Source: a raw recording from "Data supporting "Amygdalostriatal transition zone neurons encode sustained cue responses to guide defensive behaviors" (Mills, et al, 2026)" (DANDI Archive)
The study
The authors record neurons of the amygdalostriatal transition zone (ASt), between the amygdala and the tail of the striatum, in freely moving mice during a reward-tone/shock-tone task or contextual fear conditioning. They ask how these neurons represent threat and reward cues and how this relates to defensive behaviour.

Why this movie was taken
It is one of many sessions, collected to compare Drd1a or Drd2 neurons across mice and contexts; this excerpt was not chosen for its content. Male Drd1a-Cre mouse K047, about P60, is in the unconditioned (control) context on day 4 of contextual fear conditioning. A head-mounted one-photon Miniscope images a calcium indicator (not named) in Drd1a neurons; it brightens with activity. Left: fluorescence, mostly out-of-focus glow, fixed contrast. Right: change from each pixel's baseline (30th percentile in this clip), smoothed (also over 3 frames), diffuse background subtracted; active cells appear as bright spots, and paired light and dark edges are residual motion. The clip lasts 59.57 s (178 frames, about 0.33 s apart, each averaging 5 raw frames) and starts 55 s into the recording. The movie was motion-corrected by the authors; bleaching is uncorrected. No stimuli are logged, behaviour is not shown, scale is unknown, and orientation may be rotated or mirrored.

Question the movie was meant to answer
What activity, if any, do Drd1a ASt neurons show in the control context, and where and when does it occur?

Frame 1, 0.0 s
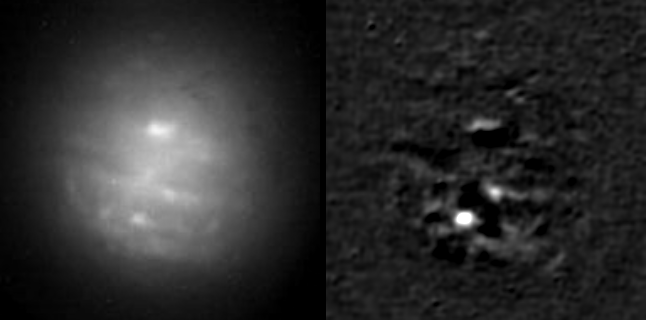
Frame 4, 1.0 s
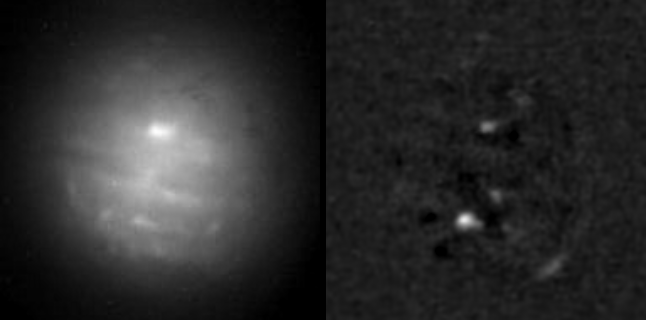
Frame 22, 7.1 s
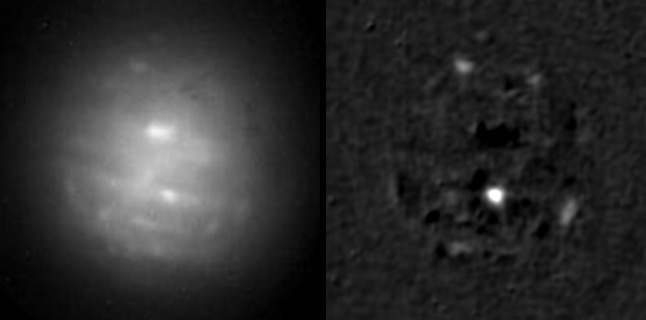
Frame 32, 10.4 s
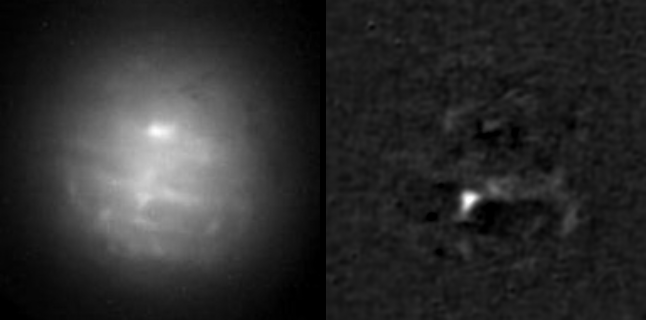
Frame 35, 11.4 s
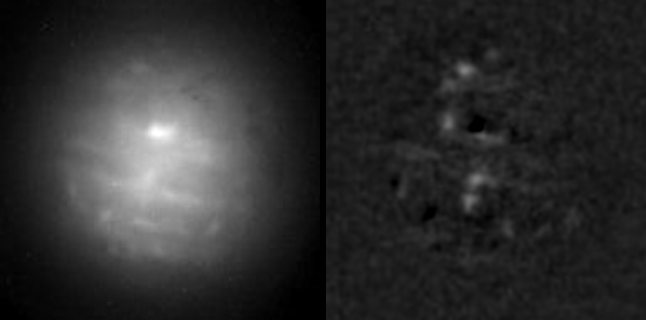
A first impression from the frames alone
The middle edge neuron is a dark, soma-shaped spot for about 12 s, then steps up to a weakly raised state. Seen: in sampled frames from 0 to 11.8 s (clearest at 3.4, 5.0 and 8.4 s), a compact dark oval persists where the middle edge cell later fires. It has the same tilt as that cell's bright shape at 36.7 s. It stays dark while the tissue is quiet and no bright cell is next to it, so a shift or a subtraction halo explains it poorly. It is gone by 13.5 s, and weak brightness is then usual there (16.8 to 20.9 s, 28.6 to 34 s). The notes do not mention it. Inference: with a 30th-percentile baseline, a cell weakly active for most of the clip looks dark when truly silent. The dark spot may therefore mark the cell's resting level, and its loss a change from silence to low ongoing firing. Slow focal drift is the main alternative.

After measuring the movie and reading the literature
A dark cell-sized spot slowly brightens, then fades
In one minute of recording from one mouse, a cell-sized dark spot stays at what looks like its resting brightness for about 8 seconds, brightens slowly together with a few other spots, fades most of the way back by about 54 seconds, and is shaped differently from the quick flashes seen at the same place.

Some decisive tests could not be run: no full session, behaviour video, raw-rate data or focus reference was available. What follows concerns one site in one minute from one mouse, and its cause is untested.

The first reader saw a dark, cell-shaped spot where an edge neuron later fires and proposed a switch from silence to weak ongoing firing. The spot is real. It does not depend on the display baseline: local contrast in the fluorescence panel rises from 8.96% to 11.51%, the largest change in the field.

That dark means rest is well supported. In the same mouse's other session the site's median is 8.94, and at 5 of 5 similar sites that session lies nearer the early level, one nearly a tie. The percentile baseline of this excerpt therefore created the darkness, but not the change in brightness.

The rest of the story changes. The rise is a ramp of roughly 8 to 19 s, not a step, and it fades to near rest by about 54 s. It is shared by a second dark oval and three weaker sites, but these were chosen for that change, and only 1 of 4 follows the main site clearly later on. The 18 cells with fast events show no common slow change.

The slow signal and the flashes also differ in shape. All 4 slow windows show a tilted oval; all 4 flashes, two in each session, are nearly round. Round shapes injected at the slow signal's strength looked tilted in at most 2% of trials, so noise and projection do not explain it. Averaging of 5 raw frames could blur a flash if the tissue jerks, which I could not test; smoothing in the right panel is not involved because shapes came from the left panel. The simplest reading is two overlapping sources (about 60%). Against it, centres coincide, the footprints correlate at 0.85, and the fast part rises slightly at 35-42 s, so one cell with differing soma and dendrite signals remains possible.

Focal drift is the main technical rival (about 15%). Overall brightness rises near 10 s and landmark traces drift slightly with the site, but landmark contrast changes by only a few percent and a contrast, blur and shift model predicts none of the rise. Drift affecting one depth only is not excluded.

The source paper reports no context difference in Drd1a activity and describes no slow states in the passages read. The nearest known result is slow, spike-independent calcium transients in striatal slices (PMC3893197). What is new is one unexplained in vivo example, of modest interest.

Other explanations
1. The firing middle cell itself changes from silence to low ongoing firing (about 20%). For: same centre; raised before its first transient at 22.9 s; small fast-part rise at 35-42 s. Against: gradual, reversible, shape, no lasting step in the fast part.
2. Focal drift (about 15%). For: 5 sites rise together, overall brightness rises about 3 raw units near 10.3 s, mean shift changes 0.5-0.7 display px, and in frames 9-45 the dark landmark and fibre floors correlate with the site (-0.82, -0.59). Against: 8 of 8 dark, vessel or edge landmarks outside the active cells keep 0.93-1.05 of contrast, others 0.92-0.99 (one site, st_b4, changes because of nearby activity: 1.28); contrast, blur and shift fitted to 26,960 static pixels explain 3% of the change and predict -0.01 against 2.73. Drift seen only by cells at another depth is not excluded.
3. Lateral motion (under 3%): single-signed, survives shift correction.
4. Bleed or halo from the outer edge cell (under 3%): rise begins at 8-11 s, before that cell's first event near 14.5 s; largest when it is quiet. It may distort the last seconds.
5. Shared neuropil (about 8%): trace is normalised to local background; after 15 s r with global is -0.07, but +0.56 over the clip and 0.84 in frames 9-45.
6. Bleaching: wrong sign.

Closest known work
Nearest: PMC3893197 (opened in passages): spontaneous slow calcium transients in striatal putative neurons and astrocytes in slices, TTX-resistant, median 18 s, 5% over a minute in neurons. Same: tens-of-seconds elevation in striatal cells. Differs: slice, ratio dye, not Drd1a-defined, not ASt; spikes not excluded here. Left as new: one in vivo example in a Drd1a ASt field, cause unknown.
PMC6927941 (opened in passages): same phenomenon, up to about 300 s, store-operated channels.
PMC7815594 (opened in passages): tonic activity raises baseline, so silence reads as negative; same logic, zebrafish and simulation.
PMC6338468 (opened in passages): regular firing of cholinergic cells hides in F0 in striatal microendoscopy.
PMC11057506 (opened in passages): warns that out-of-focus somata and neuropil contaminate striatal somatic traces.
PMC12844889 (opened in passages): direct-pathway co-activity and movement, event-based.

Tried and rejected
Step model. Contrast/blur/shift model. Population-wide slow change: not above shuffle here. Frame-difference variance as a firing sign: 0.246 early, 0.367, 0.542, 0.29 later, but windows include transients and static sites vary too: uninformative. Image motion as behaviour proxy: 0.45, 0.50, 0.38, 0.36 px per frame by epoch, no clear change. Return to rest as a feature of all 5 sites: rejected; only the main site comes close, the others reach 3.42 v 3.04, 11.58 v 10.89, 2.24 v 1.80, 0.23 v -0.49 (lowest 5-frame means). Earlier wording that the fast source is flat: softened after held-out footprints. First registration script failed and was rerun.

